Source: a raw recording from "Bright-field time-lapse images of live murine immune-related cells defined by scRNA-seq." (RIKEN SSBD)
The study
The depositors filmed single live mouse cells, then isolated each with an automated cell picker and profiled it by single-cell RNA sequencing, which assigned its type. One set covers three cell lines (T cell, leukemia, hematopoietic progenitor); the other covers primary peripheral blood mononuclear cells (CD4+ T, CD8+ T and B cells).

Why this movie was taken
It is one of many recordings pairing a cell's label-free appearance over time with its sequencing-defined type; it was not chosen for any event and may be uneventful. It shows one primary blood B cell. No treatment, stimulus or control is recorded; medium, temperature and substrate are unknown. Single greyscale panel, transmitted light, one focal plane, Nikon Ti2-E, 20x objective. There is no fluorescent marker: brightness is optical contrast and depends on focus. 30 frames, 1 min apart, 0 to 29 min. The field is a 32 x 32 µm crop, enlarged 4x (0.08 µm per pixel as shown; original 0.32 µm), with fixed contrast and no frames dropped or averaged. The crop appears to be re-centred on the cell in each frame (inferred), so travel cannot be measured. Any other cell in view is of unknown type.

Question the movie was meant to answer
What do the outline, size, internal texture and optical contrast of a live B cell look like over about half an hour, and do they change?

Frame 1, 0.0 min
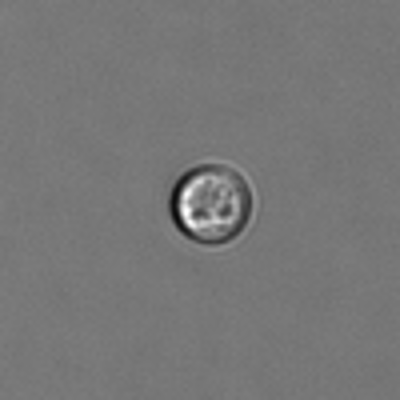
This is a single mouse blood B cell, assigned to that type by its transcriptome after filming. A resting B cell is mostly nucleus, with condensed chromatin inside a thin shell of cytoplasm that holds a few mitochondria and little secretory machinery. Under the plasma membrane, an actin cortex tethered by ERM proteins holds the cell round and supports short microvilli, too fine to resolve here. In other work, chemokine or antigen makes lymphocytes remodel this cortex within minutes, polarising to crawl or spreading on a surface. With no recorded stimulus, the movie asks how far the cell's shape and interior drift on their own over half an hour.

At the start the cell is unpolarised. Its outline is smooth and nearly circular, about 6.5 µm across, the size expected of a small, non-blasting lymphocyte, and it shows no lamellipodium, uropod or bleb, so cortical tension is probably even around it. The crisp, refractile edge argues for an intact membrane, though it cannot prove viability. Inside, two dark patches lie toward one side of a mottled interior, probably dense chromatin clumps, although organelles overlying the nucleus or focus could give the same contrast. A pale band beyond them may mark the nuclear edge facing a slightly thicker pocket of cytoplasm.

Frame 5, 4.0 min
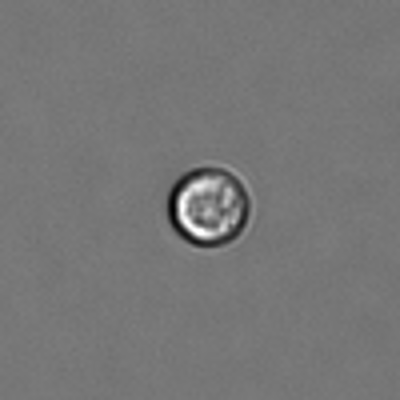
The B cell is being carried across the dish while its surface stays still and its interior changes. Measured against fixed background texture, it travels roughly 6 to 10 µm each minute in one general direction, yet its outline stays round, about 6.5 µm across, with no protrusion or bleb. Crawling would need a polarised shape, so this is probably passive drift of a settled, weakly attached cell, although a slow stage drift would look the same.

Inside, the two dark patches are no longer recognisable by 1 min. Some mottling carries over from 1 to 2 min, but little survives from 3 to 4 min. Condensed chromatin in other interphase cells shifts only fractions of a micron over minutes, so the patches were probably not clumps rearranging within a stationary nucleus. The whole cell may be tumbling, or the nucleus may be turning inside it. The grey pocket beyond the pale band fits turning: it lies about an eighth of a turn counterclockwise by 1 min and roughly a quarter turn by 3 min, though one-minute sampling cannot trace it continuously. Mitochondria moving over the nucleus, or small focus changes, remain alternatives. The bright inner crescent keeps its side, so it is probably lensing rather than an organelle.

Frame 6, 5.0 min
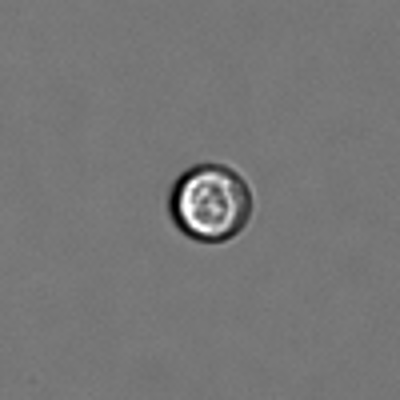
The B cell now presents a clearer off-centre arrangement. A mottled, rounded body lies to one side, and a smoother grey crescent, about 1 µm wide at its thickest, separates it from the cell edge on the opposite flank. This is probably the nucleus with its clumped chromatin, next to the thicker pocket of cytoplasm where a lymphocyte usually keeps its centrosome, Golgi and most mitochondria. A minute ago that flank held bright and dark streaks. The cell or its nucleus may have turned to show the pocket edge-on, but the rim has also broadened and its halo faded, so a focus shift could account for part of the change.

The bright crescent now continues around most of the mottled body, so the earlier reading of it as lensing alone was probably too narrow: part may follow the nuclear border. The cell stays round and about 6.5 µm across, with no sign of swelling or polarised crawling.

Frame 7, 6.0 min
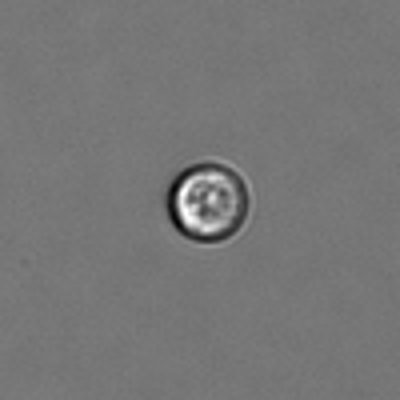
The B cell's nucleus-and-pocket asymmetry has mostly disappeared from view within one minute. The mottled body, probably the nucleus, now sits nearly concentric with the outline, and only a narrow grey margin remains where the smooth crescent was. The cell or its nucleus has probably turned, bringing the cytoplasmic pocket above or below the nucleus. The nucleus sliding back toward the centre would look similar. The outer halo has also returned, so focus shifted too, and the crescent at 5 min is weaker evidence for a fixed pocket than it seemed.

Several dark patches, each roughly 0.5 to 1 µm, now surround a pale spot, in an arrangement that cannot be matched to the previous one. Mouse lymphocyte nuclei cluster their pericentromeric heterochromatin into chromocentres of about this size, so some patches may be these, but overlying mitochondria would look alike without a DNA label. The outline remains round and about 6.5 µm across, so whatever moved inside did not involve visible cortical remodelling.

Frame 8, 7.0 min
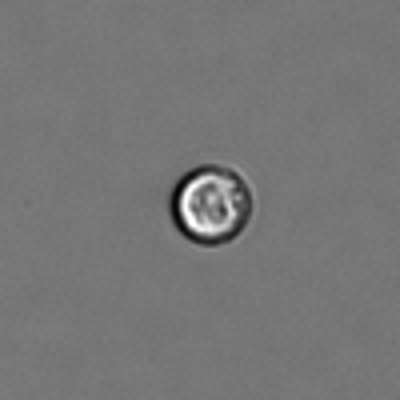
The B cell again shows its nucleus off-centre beside a thicker pocket of cytoplasm, and this time the pocket has contents. The bright border around the mottled body, probably the nucleus, has pulled in and flattened on one flank. Between it and the plasma membrane lies a pocket about 1.5 µm wide, rim included, holding a bright spot of roughly 0.5 µm and a few dark grains. In lymphocytes this is where the centrosome, Golgi, mitochondria and vesicles usually gather, often against a shallow nuclear indentation. The spot could be a vesicle or lipid droplet, or simply interference between neighbouring organelles.

The rim has thickened and the halo has faded at least as much as at 5 min, so a focus shift could again have helped bring the pocket out. Defocus alone explains the flattened border and its grainy contents less easily, so a real pocket that turns in and out of view remains likely but unproven. Organelles moving around a stationary nucleus remain possible. The outline stays round at about 6.5 µm with no bulge over the pocket, so the rearrangement is internal or a turn of the whole cell, without visible polarisation.

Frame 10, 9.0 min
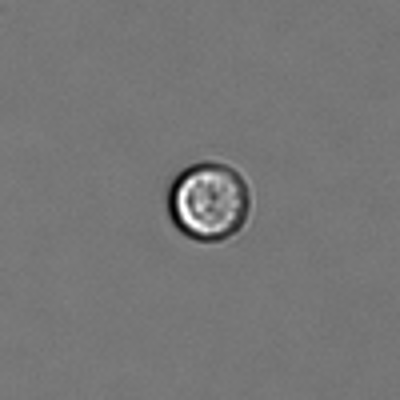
The B cell loses its thick cytoplasmic pocket from view in two steps. At 8 min the pocket is a fainter, mostly grey margin and its bright spot can no longer be identified; by 9 min the mottled body, probably the nucleus, looks nearly concentric, with several small dark patches spread across it. The rim thins by about 0.1 µm between 7 and 8 min, so refocusing could account for part of the first step. Part of the mottling stays in place from minute to minute, so any turning was probably modest; the nucleus recentring or organelles dispersing could look similar.

Turning would not need cytoskeletal motors. The cell is still drifting about 8 µm per minute against fixed background marks, as a weakly attached cell would. By a simple estimate, a free sphere this size in watery medium rotates tens of degrees per minute by thermal motion alone, enough to scramble the pattern between frames, although nearby substrate would slow it.

The brightest crescent keeps its side while the interior changes, so that part is probably lensing after all. The outline remains round, about 6.5 µm across, without protrusions, so there is still no visible polarisation or spreading.

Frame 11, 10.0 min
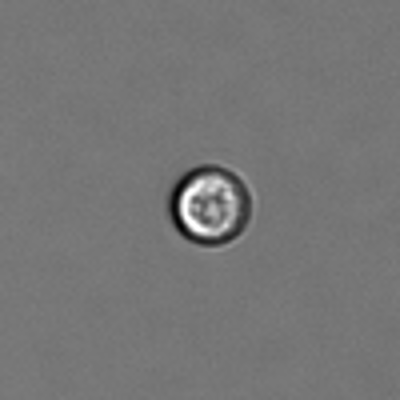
The B cell's probable nucleus looks off-centre again, only a minute after appearing nearly concentric. Its bright border has flattened on the flank opposite the brightest crescent, and the margin there has widened from about 0.9 to 1.2 µm, rim included. The cytoplasmic pocket may be coming partly back into profile, but no grains or vesicle-like spot can be made out in it. The rim has thickened by nearly 0.1 µm around the whole cell, as it also did when the pocket appeared at 5 and 7 min, so focus probably accounts for part of the widening and this is a weaker case than at 7 min.

The scattered dark patches have given way to larger ones around a pale centre, broadly like the 6 min view but not matchable patch by patch. In mouse nuclei, chromocentres often cluster around nucleoli, which could produce such a ring, though overlying mitochondria could too.

The asymmetry comes and goes while the outline stays round at about 6.5 µm, which fits random turning of the cell or nucleus better than progressive polarisation.

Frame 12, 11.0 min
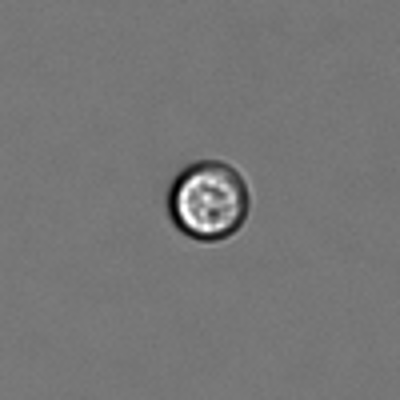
The B cell has probably turned again, carrying its cytoplasmic pocket partway round the cell. The grey margin beside the probable nucleus has narrowed on the flank where it was widest a minute ago. A broader, hazier margin now lies on the adjacent flank, roughly an eighth to a quarter turn away. Uneven illumination would have stayed in place, as the brightest crescent does, so this slightly strengthens the case for a real pocket. Organelles shifting around the nucleus could still produce it.

Inside, the ring of patches around a pale centre has become an elongated dark band, a separate compact dark patch about 0.5 to 1 µm across, and a small bright spot between them. No simple in-plane turn maps one pattern onto the other, so any rotation probably also tilted the cell or nucleus. The ring was therefore a passing view, and weak evidence for chromocentres around a nucleolus. The round, smooth outline shows no accompanying protrusion or polarisation.

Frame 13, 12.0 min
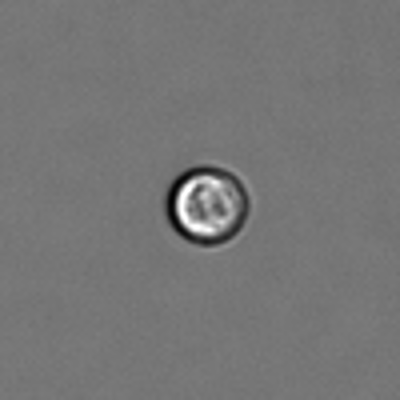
The B cell's cytoplasmic pocket has come back into clear profile, on roughly the flank where it was only a hazy margin a minute ago. A pale, nearly straight border now separates the mottled body, probably the nucleus, from a pocket about 1.3 µm wide including the rim, which holds a small dark grain. The grain could be a mitochondrion or vesicle, but it is close to the resolution limit. The view resembles that at 7 min, so a flattened nuclear face beside an organelle-bearing pocket is probably a lasting feature of this cell. The top rim has also sharpened, so a small focus change may have helped reveal it.

Inside, two elongated dark patches now flank a paler strip, and neither can be matched to the earlier band or compact patch. Tilting of the cell or nucleus remains the simplest explanation, with organelle movement still possible. The outline stays nearly circular at about 6.5 µm, with no protrusion over the pocket, so the asymmetry is still confined to the interior.

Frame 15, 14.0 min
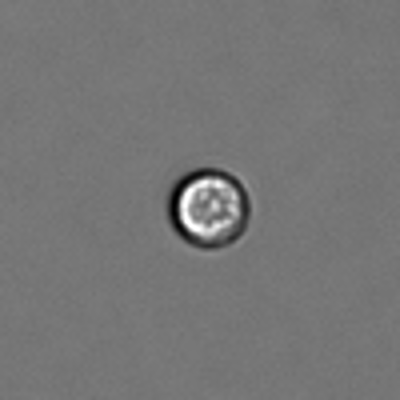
The B cell's internal asymmetry has probably swung about a quarter turn around the cell in two minutes. By 14 min the pocket lies between a flattened, scalloped nuclear border and the membrane, about 1.3 µm wide including the rim, displaced clockwise from its flank at 12 min. At 13 min the probable nucleus looked nearly concentric, with only a hazy margin toward the new flank.

The pale strip between two dark regions at 13 min may be the strip seen at 12 min, also tilted clockwise, which would suit nucleus and cytoplasm turning together. The interior as a whole matches no better after such a turn than unrelated minutes do, so the strip is a hint and not a tracked structure. By 14 min a network of smaller patches around a bright spot replaces it, so out-of-plane tilt or organelle movement probably contributes too.

The outline departs from a circle by only about 0.1 µm in both minutes, too little to show any cortical change over the pocket, so there is no sign of polarisation.

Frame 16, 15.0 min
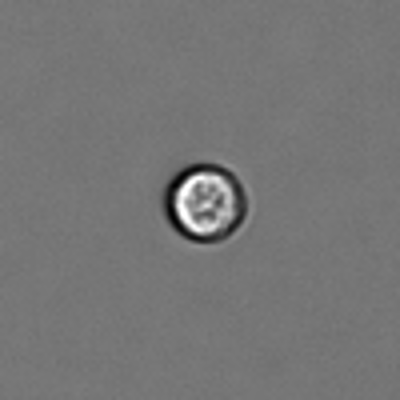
The B cell has probably turned again, taking its cytoplasmic pocket partly out of profile. The scalloped nuclear border is gone, leaving only a small grey notch near the membrane. A hazier margin about 1.1 µm wide now lies on the adjacent flank, counterclockwise of the pocket at 14 min. If these are the same pocket, the swing has reversed since 12 to 14 min, which fits random thermal turning better than steady, motor-driven rotation. Organelles shifting beside a stationary nucleus could still produce it.

Inside, the fine network has given way to larger dark patches around a bright centre. The central spot may persist from 14 min, but the patches cannot be matched, so some tilt is likely.

The outline shows a blunt corner beside the hazy margin, but it departs from a circle by less than 0.2 µm, below what this image can resolve with confidence. A slight cortical irregularity over the pocket and a focus effect are equally possible. The cell stays about 6.5 µm across, with no protrusion or clear polarisation.

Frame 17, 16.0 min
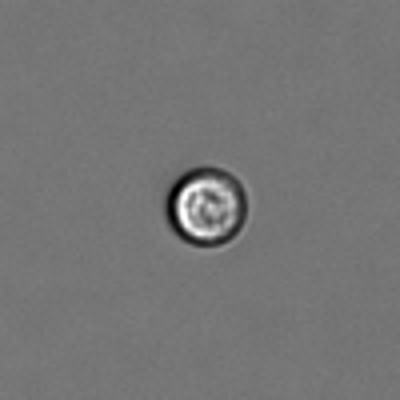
The B cell has probably turned further, leaving its cytoplasmic pocket mostly out of profile. The small notch and broad hazy margin of 15 min are gone, and the probable nucleus looks nearly concentric. Only a faint grey thickening of the margin remains, about an eighth of a turn further counterclockwise. If that is the pocket's edge, the reversed swing has continued for a second minute, but two steps in one direction are still compatible with random turning.

Inside, a curved dark band and a separate oblique dark patch now partly enclose a pale centre. They cannot be matched to the earlier patches, so tilt or organelle movement probably contributes.

The blunt corner in the outline has disappeared along with the broad margin. That fits a slight irregularity over the pocket turning out of view, although cortical relaxation or focus could also explain it. The cell is again round, about 6.5 µm across, with no protrusion.

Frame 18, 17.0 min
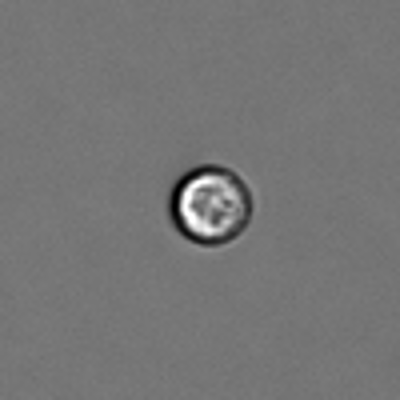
The B cell has probably tilted again, showing a new face of its nucleus without carrying the cytoplasmic pocket clearly back into profile. The curved band and oblique patch of 16 min are gone. A broad grey region and two compact dark patches about 1 µm across now sit around a pale centre, with a paler strip between them. No in-plane turn clearly matches the two patterns, so out-of-plane tilt or organelles passing over the nucleus probably contributes. The patches are large enough to be chromocentres, but remain unidentified without a DNA label.

The margin gives no clear direction this time. A small notch lies near the faint thickening of 16 min, while a hazier grey margin with a faint grain appears clockwise of it. The counterclockwise swing therefore cannot be shown to continue, which is compatible with random turning.

The outline is slightly flattened beside the notch, too little to separate from focus. The cell stays about 6.5 µm across, without protrusions.

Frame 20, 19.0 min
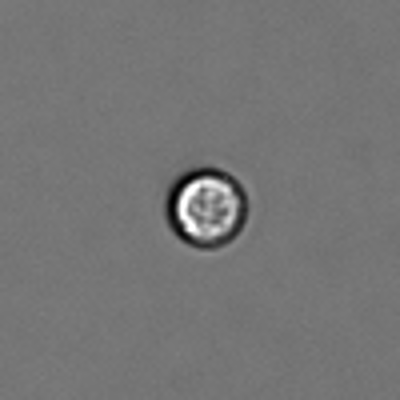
The B cell has probably kept tumbling, but by a smaller step between 18 and 19 min than in most minutes. At 18 min a bright central spot appears, with a dark streak running from below it through the bright border. By 19 min both are gone, and at least four smaller dark patches are spread across a nearly concentric nucleus. Even so, part of the overall texture keeps its place, which would fit a slight tilt or an organelle leaving the view better than a large turn.

A small notch now cuts the bright crescent about an eighth of a turn clockwise of the streak's end. Both could mark one nuclear indentation or organelle, but the rest of the texture does not turn with it, so a structure carried round by the whole cell is unlikely. The crescent is probably still mainly lensing, locally interrupted by a dense structure near the cell edge.

The thick pocket is not in clear profile. The bright spot may be an organelle, or light focused between dense patches. The outline stays smooth and about 6.5 µm across, so there is still no visible swelling, protrusion or polarisation.

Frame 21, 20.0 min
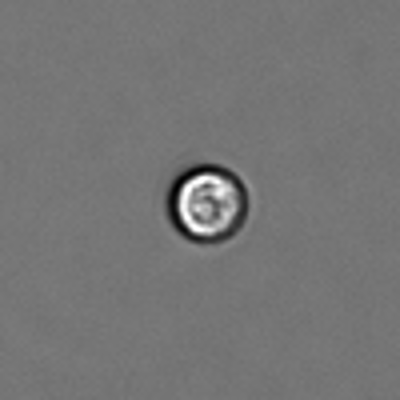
The B cell has probably tilted again, replacing the scattered dark patches with a curved dark band that partly encircles a pale area about 1 µm across, off-centre in the probable nucleus. A separate dark patch and a bright spot lie beyond the band. Partial rings around a pale centre also appeared at 6, 10 and 16 min, so I dismissed the 10 min ring too readily as a passing view. One lasting structure, such as a nucleolus bordered by condensed chromatin, could come back into view as the cell tumbles, though the rings do not match in detail and overlying organelles could mimic them.

The notch has gone and the bright crescent is unbroken on its usual side, as expected if a dense structure turned away from a mainly lensing edge. A slight focus change could also have hidden it. No thick cytoplasmic pocket is clearly in profile, and the outline stays smooth, round and about 6.5 µm across, without polarisation.

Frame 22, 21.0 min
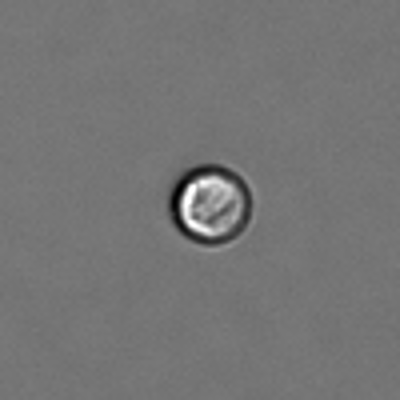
The B cell has probably tilted again, trading the curved band around a pale centre for a nearly straight dark bar about 3 µm long and 0.6 µm wide across the probable nucleus. A paler strip separates it from dark patches on the side of the bright crescent, loosely recalling the 12 min view. The bar could be a nuclear fold seen edge-on, aligned chromatin clumps or an elongated mitochondrion over the nucleus; nothing here separates these. The pale centre has not carried over, so a lasting nucleolus-like structure gains no support.

The bright crescent keeps its side but now has two straighter segments meeting at an angle, and a narrow gap. Lensing by a round cell alone should not make it angular, so the nuclear border or dense material against it probably shapes part of it. The rim and halo also changed slightly, so focus may contribute. The outline stays round at about 6.5 µm, so the angularity is internal, without visible polarisation.

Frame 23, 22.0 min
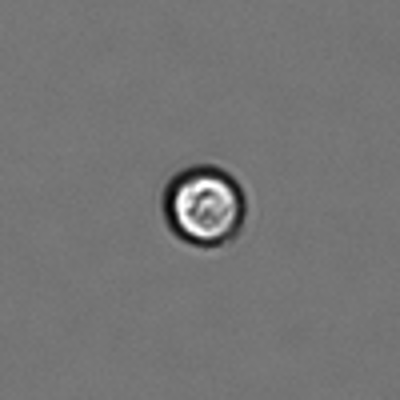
The B cell has probably tilted again, but this time the focus also moved, so the turn is harder to judge. The dark rim has thickened, the bright inner border has become a nearly complete ring, and the halo has spread and faded. The straight bar is gone; an arched dark band now curves over a pale centre, with smaller dark patches beyond it. Another partial ring modestly revives the idea of a nucleolus bordered by condensed chromatin, but defocus can create rings too.

The narrow gap in the bright border stays on nearly the same flank and looks wider. If it marks one nuclear indentation or dense structure, the cell turned little in plane.

On roughly the opposite flank, the outer rim fades and shows a small step, the sharpest break in the outline so far. It could be a slight cortical fold, an incipient bleb or uneven defocus; one frame cannot tell. The cell is still about 6.5 µm across, without clear polarisation or swelling.

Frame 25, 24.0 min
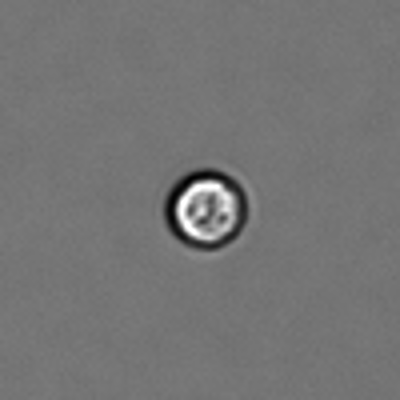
The B cell probably turned little between 23 and 24 min, after a larger turn or refocus in the minute before. The arched band of 22 min has gone by 23 min, replaced by dark patches on several sides of the probable nucleus. By 24 min, patches on one flank and on roughly the opposite side keep nearly the same places, with two others slightly shifted between them. This is the clearest carry-over so far. It suggests the patches are real structures 0.5 to 1 µm across, such as chromocentres or organelles. The cell still moved about 10 µm across the background in that minute. Rolling without slipping over that distance would have turned it about half way round, so it was probably gliding just above the substrate, with thermal turning happening to be small.

A grey margin just over 1 µm wide at 23 min, probably the cytoplasmic pocket, shrinks to an indentation on the same flank by 24 min. Slight tilt could do this, but the rim and halo also thicken, so focus contributes.

The outline step of 22 min is gone within a minute, so it did not grow into a bleb; the cell stays round, about 6.5 µm across.

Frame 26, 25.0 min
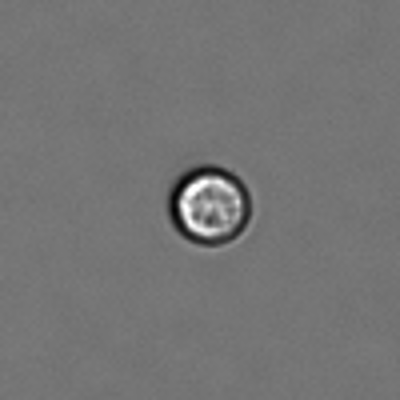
The B cell or its nucleus may have made another small turn, but this view does not establish it. The four dark patches of 24 min are fainter. A compact patch near the lower pole, a smaller one on its flank and two hazy ones elsewhere could be the same structures, all shifted counterclockwise by roughly 20 to 30°. Organelles moving independently would be less likely to shift in the same direction. However, the interior as a whole matches no better after such a turn than unrelated minutes do, and pale strips now branch from a bright centre where a dark patch had lain. Tilt, organelle movement or refocusing could equally have replaced the pattern.

The indentation in the bright border, the last sign of the cytoplasmic pocket, is gone. The rim has thinned and the halo has tightened, so refocusing could have removed it and softened the patches. The border also fades on another flank, but without contents a pocket there is only a guess. The outline stays round and about 6.5 µm across, with no protrusion or swelling.

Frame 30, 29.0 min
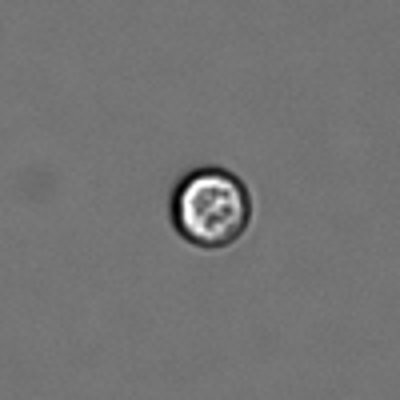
The B cell has probably kept turning as it drifts, bringing its cytoplasmic pocket back into profile before partly hiding it. At 26 min the probable nuclear border is notched beside a small grey pocket. At 27 and 28 min the nucleus looks clearly off-centre, and a pocket about 1.5 µm wide, rim included, has shifted counterclockwise. By 29 min only a small grey pocket remains, farther clockwise. The reversal fits random turning, but the pocket stays on the half of the cell away from the brightest crescent, so limited rocking or oblique lighting may contribute. The dark patches are rearranged every minute, and organelle movement remains possible.

A faint shadow shifts past the cell by roughly 7 to 12 µm per minute from 27 to 29 min, in step with the whole background texture. The shadow is therefore probably fixed and the cell is what moves. It has kept one general direction throughout while staying round, which fits a loosely attached cell carried passively better than crawling; stage drift remains possible.

A blunt corner of less than 0.2 µm beside the pocket at 27 min does not grow. The cell ends round, about 6.5 µm across: over half an hour its interior view changed repeatedly, without visible swelling, spreading or sustained polarisation.

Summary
A resting B cell is mostly nucleus, with condensed chromatin and a thin shell of cytoplasm, held round by an actin cortex under even tension. Over 29 min this cell stayed round, about 6.5 µm across, without protrusion, spreading or sustained polarisation. Yet it did not stay put: against fixed background texture it travelled about 8 µm per minute in one general direction, some 230 µm in all. A round cell moving this way is probably carried passively and weakly attached, not crawling, though stage drift is not excluded. Its interior view changed almost every minute. A mottled body, probably the nucleus, alternated between off-centre beside a pocket of probable cytoplasm (clearest at 3, 5, 7 and 27–28 min) and nearly concentric (6, 9, 16 and 19 min). The pocket seemed to swing counterclockwise from 0 to 5 min, clockwise from 12 to 14 min and back by 15 min. The texture clearly kept its place only between 23 and 24 min. Random turning of a loose cell explains much of this, since thermal motion could turn it this fast, but organelle movement and focus changes remain possible contributors. A small step in the outline at 22 min did not grow.

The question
The movie answers partly. The live B cell has a smooth, nearly circular outline and a steady projected size: the fitted diameter was 6.5 to 6.8 µm, and its slight rise follows rim thickening, so it need not be growth. Other departures from a circle were under 0.2 µm. Volume was not measured. Its texture is mottled, with dark patches of roughly 0.5–1 µm that are rearranged between most frames. Contrast also changes: the rim is thinner and greyer at 0 min than at 15 or 29 min, which focus drift could explain. The brightest crescent shifts only about an eighth of a turn as the cell crosses the field, independently of the interior, as lensing under oblique light would. One unlabelled plane cannot separate turning, internal movement and refocusing, and one cell cannot establish what is typical of B cells.

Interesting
1. The cell drifts steadily, and its steps scatter by about 2 µm around the mean, as expected from thermal motion of an unattached sphere near a surface. Other cells in this study drift in the same general direction, and two B cells stop for minutes, so a shared flow or tilt with occasional sticking is more likely than migration. Confidence is moderate to high for travel relative to the background, moderate for passive drift. Film fixed marks on the dish and beads beside the cells, with and without an adhesive coating.

2. The pocket returns beside a flattened nuclear border, always on the half of the cell away from the brightest crescent, which free turning does not predict. It could be the centrosome–Golgi side of the cell, with something limiting its orientation, or oblique lighting could hide it elsewhere. Confidence is moderate that the pocket is real, low that turning is limited. Label centrosome, Golgi and mitochondria, and rotate the illumination.

3. The texture held between 23 and 24 min while the cell moved about 10 µm, so it was probably gliding and not rolling then. What scrambles the texture in other minutes is unsettled: one B cell in this study kept its pattern for two minutes while stopped, but another changed while stationary. Confidence is low for whole-cell tumbling over internal movement. Film every second in z-stacks, with DNA dye and a sparse surface label, in free and tethered cells.

